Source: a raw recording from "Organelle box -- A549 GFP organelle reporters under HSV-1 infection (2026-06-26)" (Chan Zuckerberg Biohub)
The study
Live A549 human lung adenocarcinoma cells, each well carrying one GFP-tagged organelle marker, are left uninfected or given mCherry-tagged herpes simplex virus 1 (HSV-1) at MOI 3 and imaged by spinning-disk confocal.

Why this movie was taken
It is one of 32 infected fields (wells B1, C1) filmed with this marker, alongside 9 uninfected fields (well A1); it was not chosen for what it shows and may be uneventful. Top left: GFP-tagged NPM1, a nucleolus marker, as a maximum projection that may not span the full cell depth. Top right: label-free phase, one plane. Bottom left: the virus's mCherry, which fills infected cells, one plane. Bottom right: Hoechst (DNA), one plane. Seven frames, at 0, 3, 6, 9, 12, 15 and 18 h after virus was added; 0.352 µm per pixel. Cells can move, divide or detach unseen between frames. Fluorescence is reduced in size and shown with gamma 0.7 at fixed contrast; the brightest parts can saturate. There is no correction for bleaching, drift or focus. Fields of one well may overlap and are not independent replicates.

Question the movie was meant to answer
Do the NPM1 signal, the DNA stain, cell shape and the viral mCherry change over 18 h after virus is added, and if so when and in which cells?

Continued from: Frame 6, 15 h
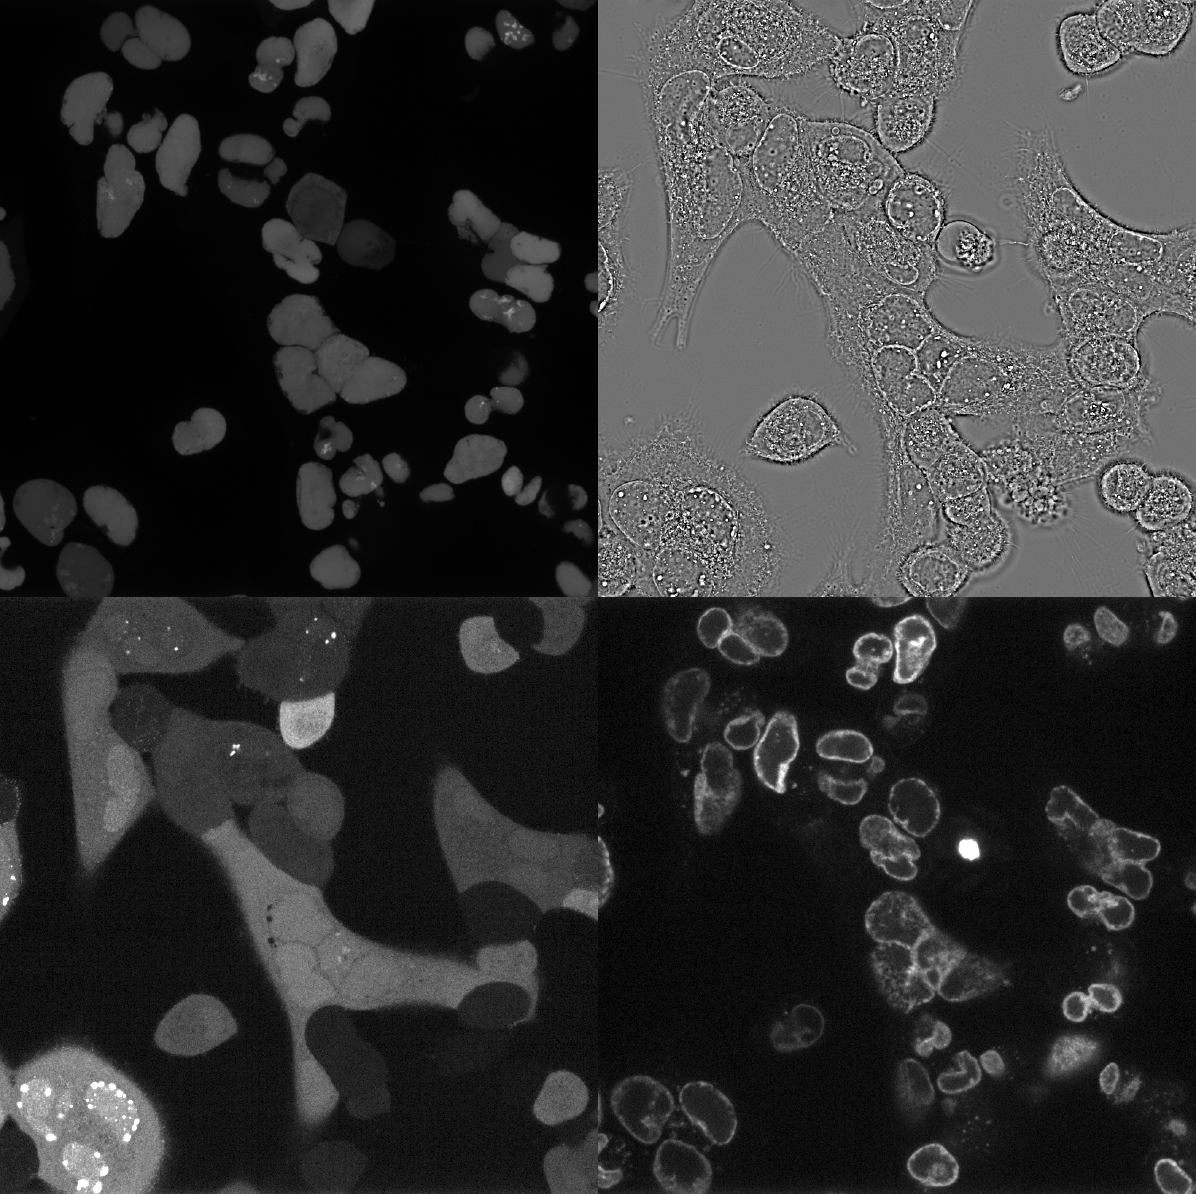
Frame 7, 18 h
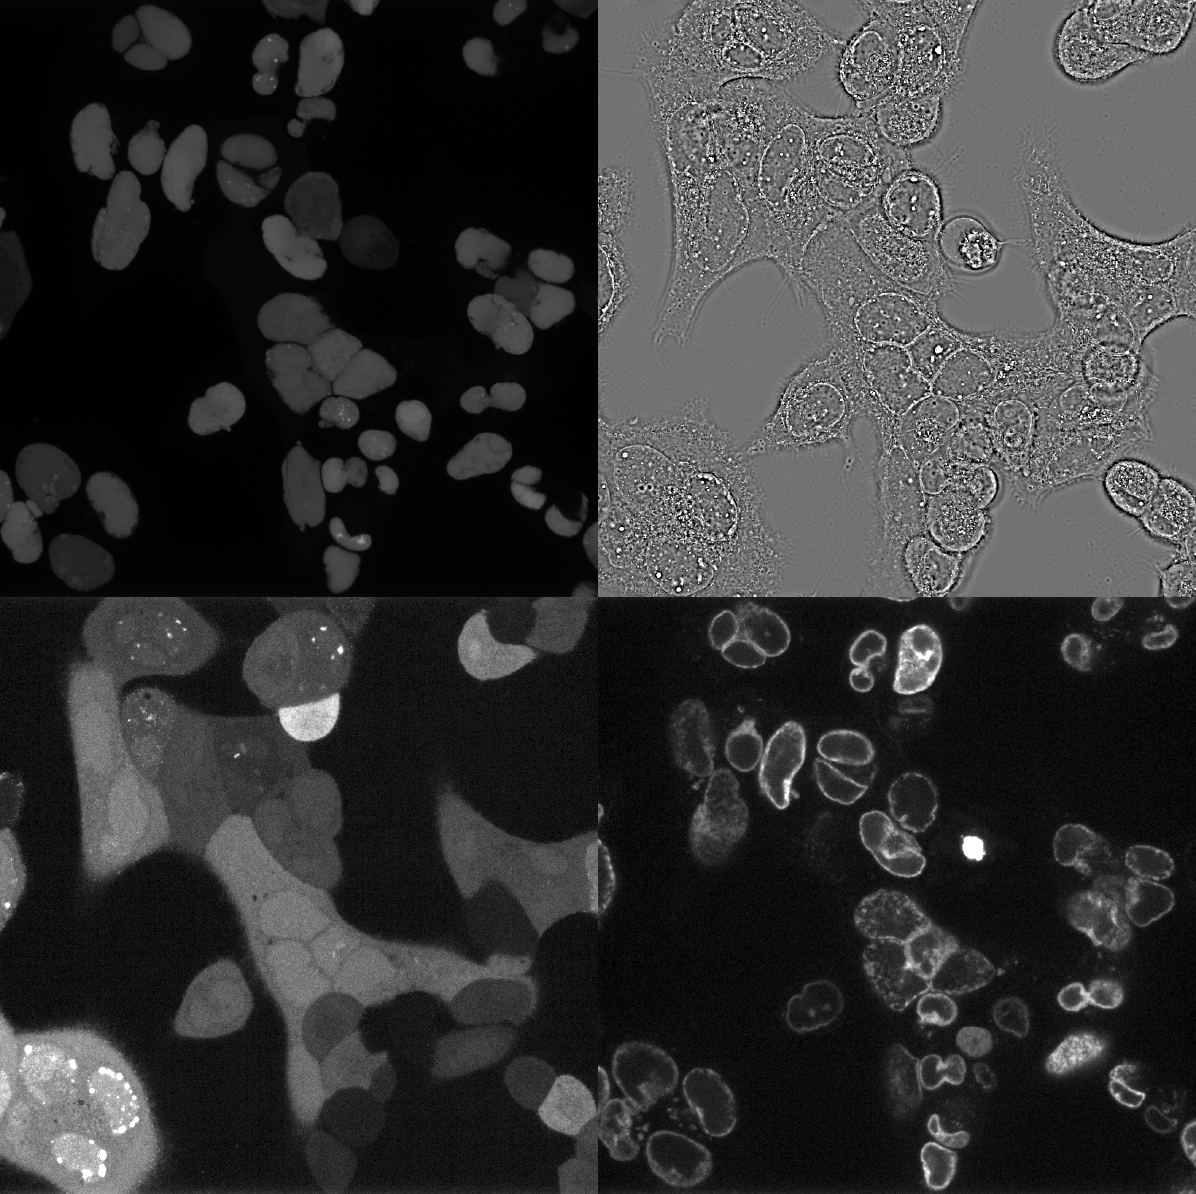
Infection has moved into a late, nearly uniform state, yet most of these cells are still attached. The isolated rounded cell has flattened around a large nucleus with nearly even NPM1, so rounding can be partly reversible, probably reflecting changing contractility and adhesion. The layer as a whole has not spread again, and its gaps remain as wide as at 15 h. The blebbing cluster is gone from its place, leaving mostly bare ground; a reporter-poor cell with an intact nucleus lies alongside, so the cluster may have shifted and flattened or detached unseen.

Late-reporting cells are catching up. The low-reporter cell below the right-hand body has gained a little mCherry and lost most nucleolar remnants. Its Hoechst now looks speckled, but it was already rim-bound at 15 h, so this probably reflects the optical plane rather than a delay in chromatin remodelling. A larger lower-right cell has gained far more reporter; its NPM1 is even while its chromatin still fills the nucleus. A small upper-left cell has brightened and gained many foci, while those in the lower-left syncytium crowd along nuclear edges.

The upper-centre pair that matched at 15 h is again divided by a sharp step, the formerly dim cell now being about 1.4 times brighter, so these two had not freely mixed. Sharp mCherry steps also persist around the central syncytium, so it has not fused with every neighbour.

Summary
HSV-1 takes over A549 nuclei, and the loss of nucleolar organisation tracks that takeover. At 0 h, most cells hold NPM1 in bright nucleoli and Hoechst fills their nuclei. By 3 h many nucleoli have become lacy, before any reporter appears. At 6 h the first cells express mCherry, and their remodelled nuclei already have weak or fragmented nucleoli and hollowed DNA. Expression spreads through the layer by 9 h, when a multinucleate body with continuous mCherry occupies the centre. Its nuclei differ at 9 h but share almost even NPM1 and rim-bound DNA by 12 h. By 15–18 h most nuclei in the field look this way, probably because replication compartments displace chromatin while nucleoli come apart. In other work the viral protein UL24 is involved in redistributing NPM1 (PMC3019417). The nucleoplasm dims as nucleoli empty, so tagged NPM1 is probably lost as well as redistributed, though the projection limits that reading. The cells meanwhile retract from 6 h, and many round up. One rounded cell spreads again by 18 h, but the gaps do not close. Most cells remain attached, so nuclear remodelling here largely precedes cell loss.

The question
All four readouts change, and comparison with uninfected fields ties the changes to infection. NPM1 loosens in many cells at 3 h, is almost even in the first reporting nuclei by 6–9 h, and in about four in five nuclei by 15 h. mCherry appears at 6 h, is widespread by 9 h and brightens through 18 h, unevenly between cells. Hoechst moves to the rim in early reporters at 6–9 h and in most nuclei by 15 h. Cells retract by 6 h, with more rounding from 9 h. Three uninfected fields imaged the same way keep compact nucleoli and chromatin-filled nuclei, show no mCherry, and spread to cover the field by 18 h; two other infected fields, one in a second well, repeat the changes. Imaging stress alone therefore does not explain the 3 h loosening or 6 h retraction. Which viral step causes them remains open, the controls come from one well, and 3 h gaps limit ordering and tracking.

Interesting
1. The lower-left multinucleate cell builds bright mCherry foci over one nucleus at 6 h, faintly over a second at 9 h and over all three by 12 h, whereas the central syncytium stays mostly diffuse although its nuclei are as remodelled. The foci therefore do not simply follow stage or reporter level. They may mark viral assembly sites or aggregates of a tagged protein; some tagged capsid proteins form such aggregates (PMC3432071). The pattern is clear, its identity uncertain. Capsid staining or correlative electron microscopy would test it.

2. Infected cells probably fuse selectively: mCherry is continuous around several nuclei, yet sharp steps beside the central syncytium persist to 18 h. Matching brightness alone misleads: two upper-centre neighbours matched at 15 h, then differed sharply again at 18 h, so one had overtaken the other. Fusion in the centre is likely but unproven. Photobleaching one region, or mixing two cytoplasmic dyes, would test continuity; blocking glycoprotein B should prevent it.

3. NPM1 dispersal and chromatin confinement need not follow a fixed order. One late-reporting nucleus has rim-bound DNA at 15 h while nucleolar remnants persist. A lower-right nucleus, if the same cell throughout, has weak nucleoli at 0 h, nearly even NPM1 from 3 h without reporter, and speckled, filled Hoechst even once mCherry rises at 18 h. Its starting state may explain this, although almost no uninfected nuclei become even. Confidence is low. Tracking cells at short intervals, with nascent-rRNA and ICP4 labels, would separate these.

